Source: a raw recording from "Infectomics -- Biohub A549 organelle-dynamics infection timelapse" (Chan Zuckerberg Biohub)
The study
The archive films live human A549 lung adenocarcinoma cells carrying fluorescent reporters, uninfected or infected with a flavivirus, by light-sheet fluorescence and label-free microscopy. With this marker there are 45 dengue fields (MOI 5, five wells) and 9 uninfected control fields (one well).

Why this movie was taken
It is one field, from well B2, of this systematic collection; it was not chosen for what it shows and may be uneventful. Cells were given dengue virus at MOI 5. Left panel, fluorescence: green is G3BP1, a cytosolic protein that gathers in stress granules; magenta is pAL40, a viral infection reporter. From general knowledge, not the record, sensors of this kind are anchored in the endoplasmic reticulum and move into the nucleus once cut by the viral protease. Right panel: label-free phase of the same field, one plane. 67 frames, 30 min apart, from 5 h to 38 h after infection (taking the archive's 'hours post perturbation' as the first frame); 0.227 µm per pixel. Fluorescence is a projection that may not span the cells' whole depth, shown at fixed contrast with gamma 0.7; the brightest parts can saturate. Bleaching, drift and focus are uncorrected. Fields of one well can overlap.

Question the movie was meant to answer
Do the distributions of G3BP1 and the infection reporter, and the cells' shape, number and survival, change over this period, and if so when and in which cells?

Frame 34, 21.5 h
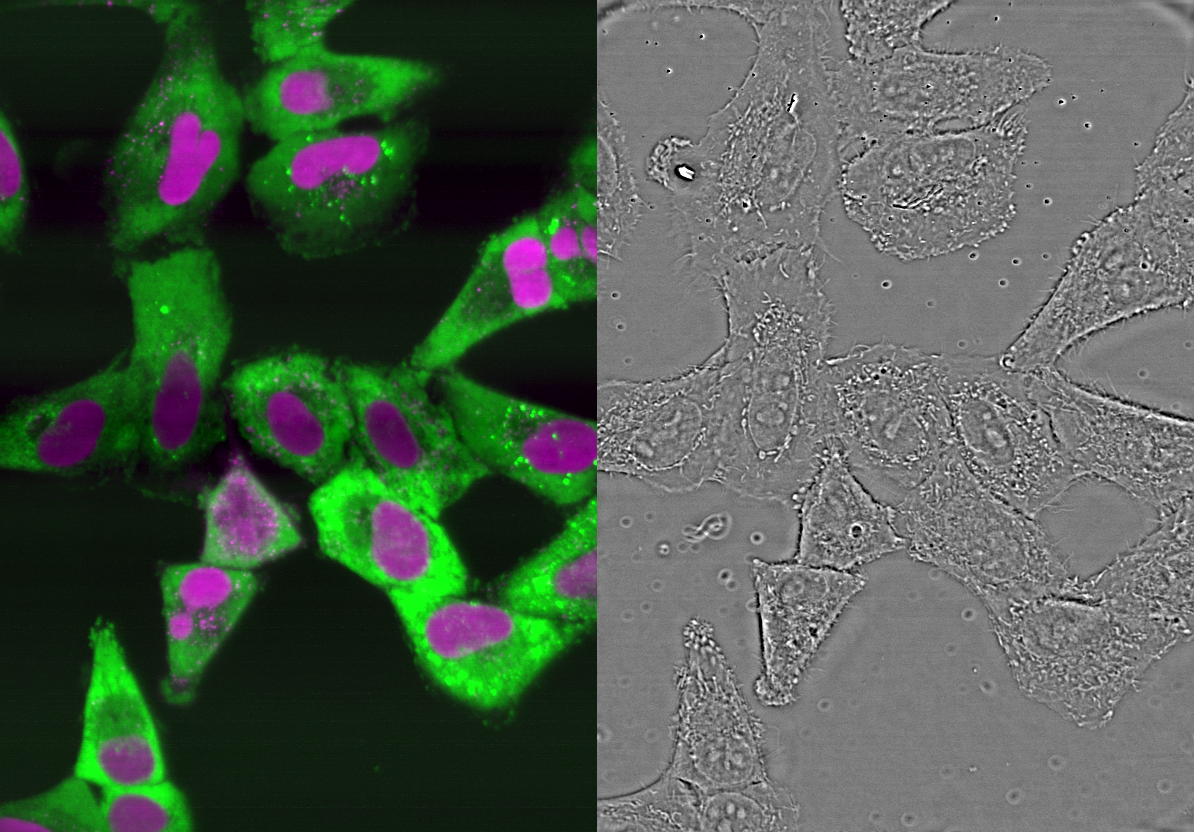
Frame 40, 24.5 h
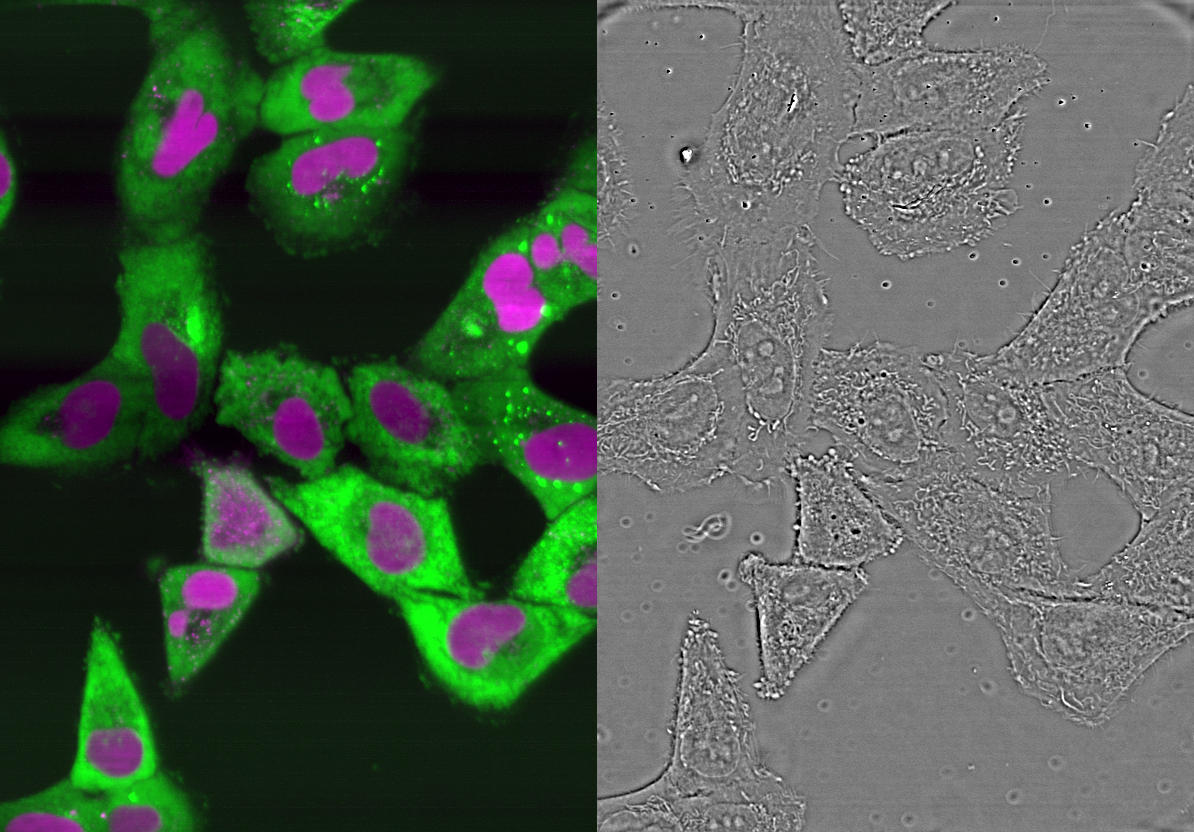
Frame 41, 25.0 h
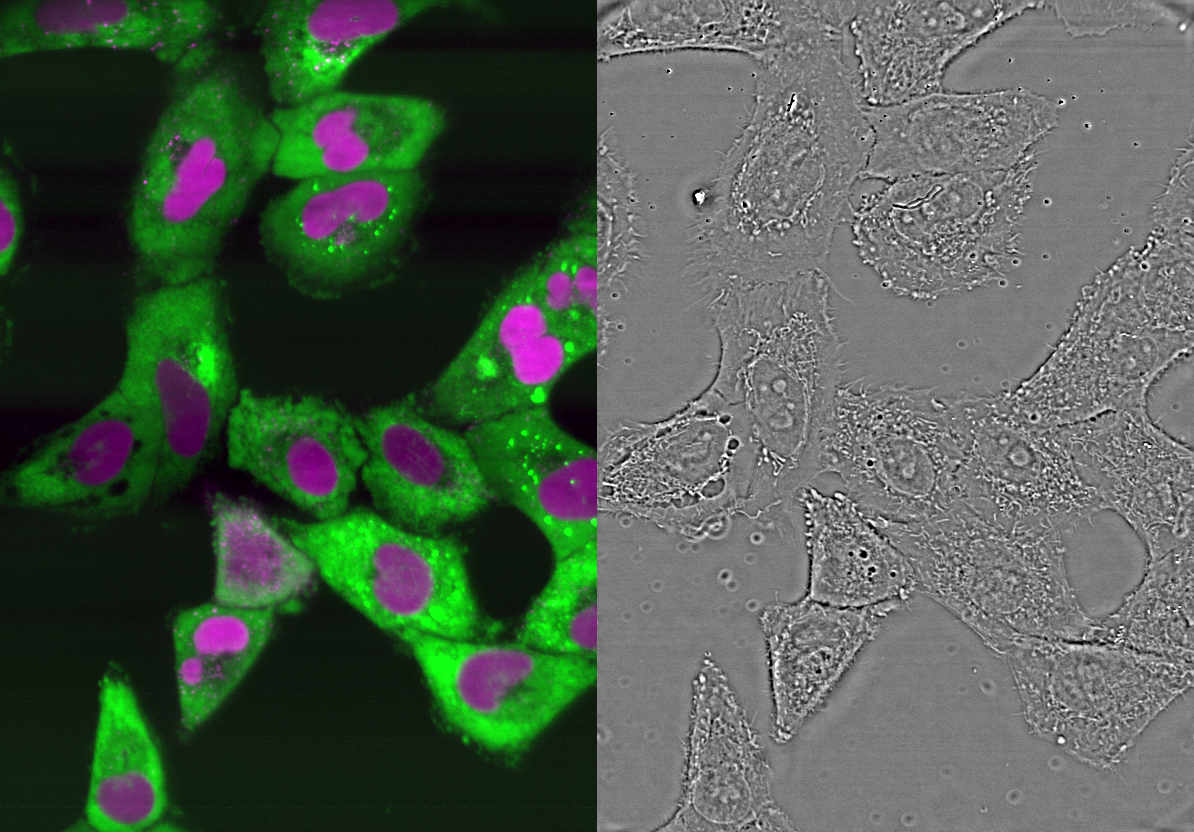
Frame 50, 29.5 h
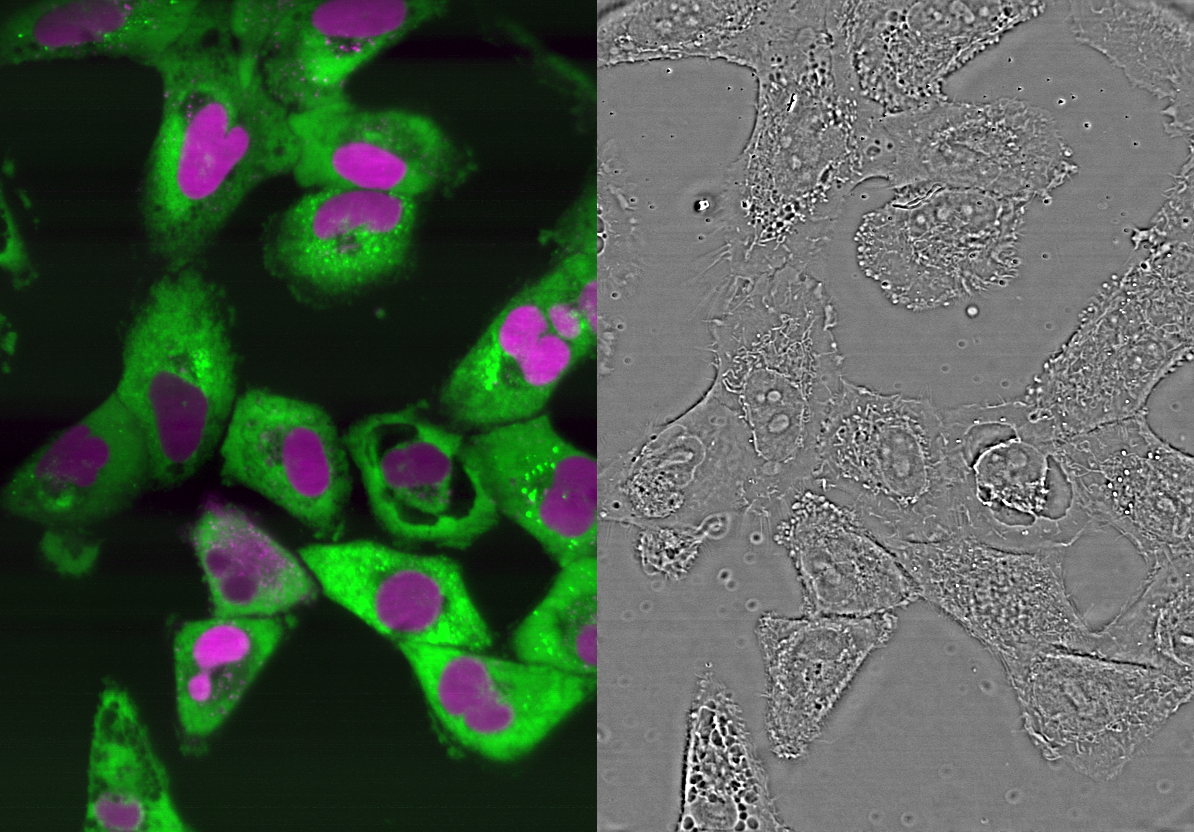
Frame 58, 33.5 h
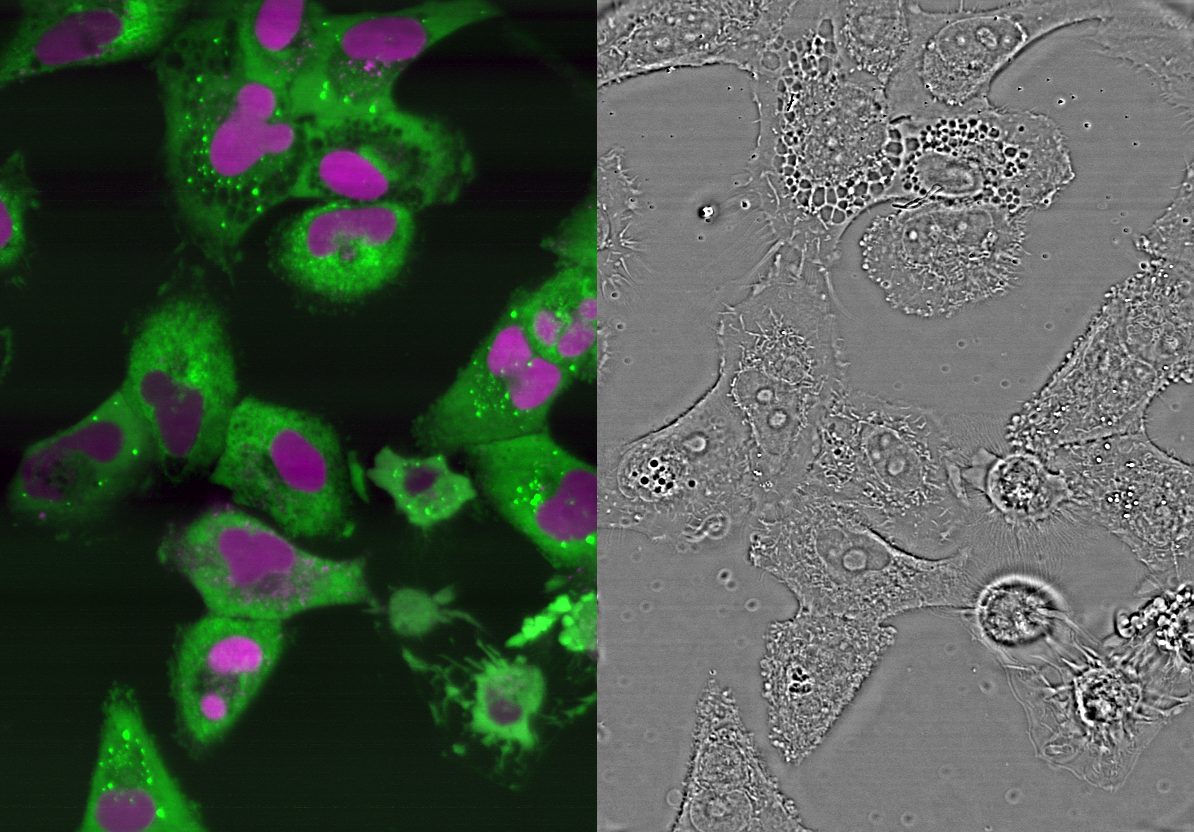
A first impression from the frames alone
Scattered G3BP1 foci seem to gather into one mass beside the nucleus before clearing. Seen: the left central cell has many scattered foci at 26.5 h, fewer foci plus a bright cap against the nucleus at 27.5 h, and is almost diffuse at 28.5 h. The upper chain cell goes from scattered foci at 25-26.5 h to one prominent mass under its nucleus at 28.5 h, then is nearly clear at 29.5 h. The multilobed daughter also has bright masses touching its nucleus at 24.5 and 27.5 h. Known: stress granules can fuse and move along microtubules, and cells can remove them by disassembly or autophagy. Inference: clearance here may pass through collection near the nucleus rather than dissolution in place. 30 min sampling does not show individual foci merging.

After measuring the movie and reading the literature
One cell's G3BP1 spots cluster, then vanish
In one of eight dengue-infected cells followed closely, scattered G3BP1 spots gave way to one clump against the nucleus that then disappeared, while the other seven did not show that sequence convincingly, so gathering is not shown to be the usual way such spots are cleared.

Tests that would settle this, minute-scale tracking through the full cell depth with markers, cannot be run on these movies, and one test that could be run came out against gathering: spots in the best cell were no nearer the nucleus than chance.

Stress granules are cytoplasmic assemblies containing G3BP1 and stalled messages. The first reader suggested that infected cells may clear them by collecting them beside the nucleus.

One of the three named cells follows that sequence. The left central cell has no foci at 26.0 h, about 35 at 26.5 h, a bright cap against its nucleus at 27.5-28.0 h, and is nearly diffuse by 28.5 h. Between 27.0 and 27.5 h the scattered excess lost 70 units and the largest object gained 55, and two other thresholds agree. That fits partial consolidation. But the largest object had first shrunk from 43 to 22, and in the next half hour the scattered foci lost another 58 units while the cap shrank as well. Summed green cannot tell dissolution from destruction, because its fluctuations match the amount in the assemblies.

The other two do not. The upper chain cell keeps several clumps on both sides of its nucleus until 29.0 h, is saturated, and first shows foci at a stage jump. The multilobed cell's patch appears together with its foci and outlasts them.

Elsewhere, one B1 cell has a patch before its foci, two B3 cells lose foci with no new mass, and one right-hand cell keeps its foci. One A2 cell shows the sequence in outline, but most scattered excess was gone by 21.5 h, before most of the mass grew. That reading is weakened by a rebound at 22.0-22.5 h, possibly from neighbours, and by a narrower region in which small-focus mass stayed flat. So 1 of 8 hand-picked cells fits convincingly. The single control field viewed shows neither structure by eye.

Projection could contribute: foci stacked in depth could look like one mass, or leave the imaged slab. Neighbours in the same frames stay unchanged, so I give this about 10%.

Best account: partial consolidation before clearance in one cell, not a general route. The data carry no paper. Coalescence of G3BP granules near the nucleus before dispersal was filmed in HeLa cells after drug stress (PMC3216988) and reviewed (PMC3132543). Flaviviruses are reported to promote granule disassembly (PMC8857493). What remains new is one example in a dengue-infected cell, and a lead, from three cells, that a juxtanuclear G3BP1 patch keeps its own timing.

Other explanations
1. Known microtubule-dependent coalescence then dispersal. For: left-cell mass balance at three thresholds. Against: spot-distance test, the cap also shrinking at 28.0 h, 7 other cells. About 55% for the left cell, 10% in general.
2. Scattered foci fade while a juxtanuclear mass forms independently. For: B1 and multilobed timing; A2, where scattered excess read 285, 131, 65 at 20.5, 21.0, 21.5 h with juxtanuclear mass 3, 3, 46, then 215 at 23.5 h. Against: A2 'others' rebounded to 80 and 158 at 22.0 and 22.5 h, possibly neighbouring cells; they read 128 before the burst; a narrower region that cut off peripheral foci showed flat small-focus mass, 48, 44, 43. About 30% for the left cell, 55% for those three cells.
3. Autophagy or aggresome. Neither supported nor excluded; about 10%.
4. Patch is G3BP1 at a viral replication or assembly region. For: seen in dengue fields and not in the one control field. Against: no viral or ER marker. About 35% for reticular patches, 10% for the cap.
5. Projection: foci stacking in depth could look like one mass, or assemblies could leave the imaged slab. Against: neighbours in the same frames are unchanged and the left-cell event follows the stage jump. About 10%.

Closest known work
NEAREST: PMC3216988 (opened, passages read): in HeLa cells, live imaging after darinaparsin removal shows small G3BP granules coalescing in the perinuclear region, then dispersing. Same sequence as the left cell; differs in stress, cell type and time scale. What is left as new is only an n = 1 example in a dengue-infected A549 cell, plus the differing timing of patch and foci in 3 cells.
PMC3132543 (opened, passages read): review of microtubule transport of granules to the perinuclear region, then disassembly; no dengue in the passages read.
PMC8857493 (opened, passages read): flaviviruses recruit VCP-NPL4 for granule disassembly; JEV and dengue promoted granules only in VCP inhibitor-treated cells. Here foci appear with no inhibitor mentioned in the record.
PMC6613768 (opened, passages read): in Zika-infected Huh7 cells G3BP1 is isolated with replication complexes and colocalises with E protein; fixed cells, another virus.

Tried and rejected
Upper chain cell mass: rejected for saturation, and its pre-foci background scored 278 units. Pixel-weighted distance suggested a shift toward the nucleus (20.0, 12.6, 9.5, 8.6 px), but spot-wise permutation did not support it. Flat summed green as evidence for dissolution: withdrawn, too noisy. Whole-field counters gave 53-99 'foci' in a control with none by eye (a first version, a check, returned nothing). B1 and B3 region masses include texture or neighbours: the B3 region scored 139-180 before its foci and 92-117 after, so only image sequence is used. The B3 cell's foci did coarsen before fading, which is a step toward consolidation but not juxtanuclear.

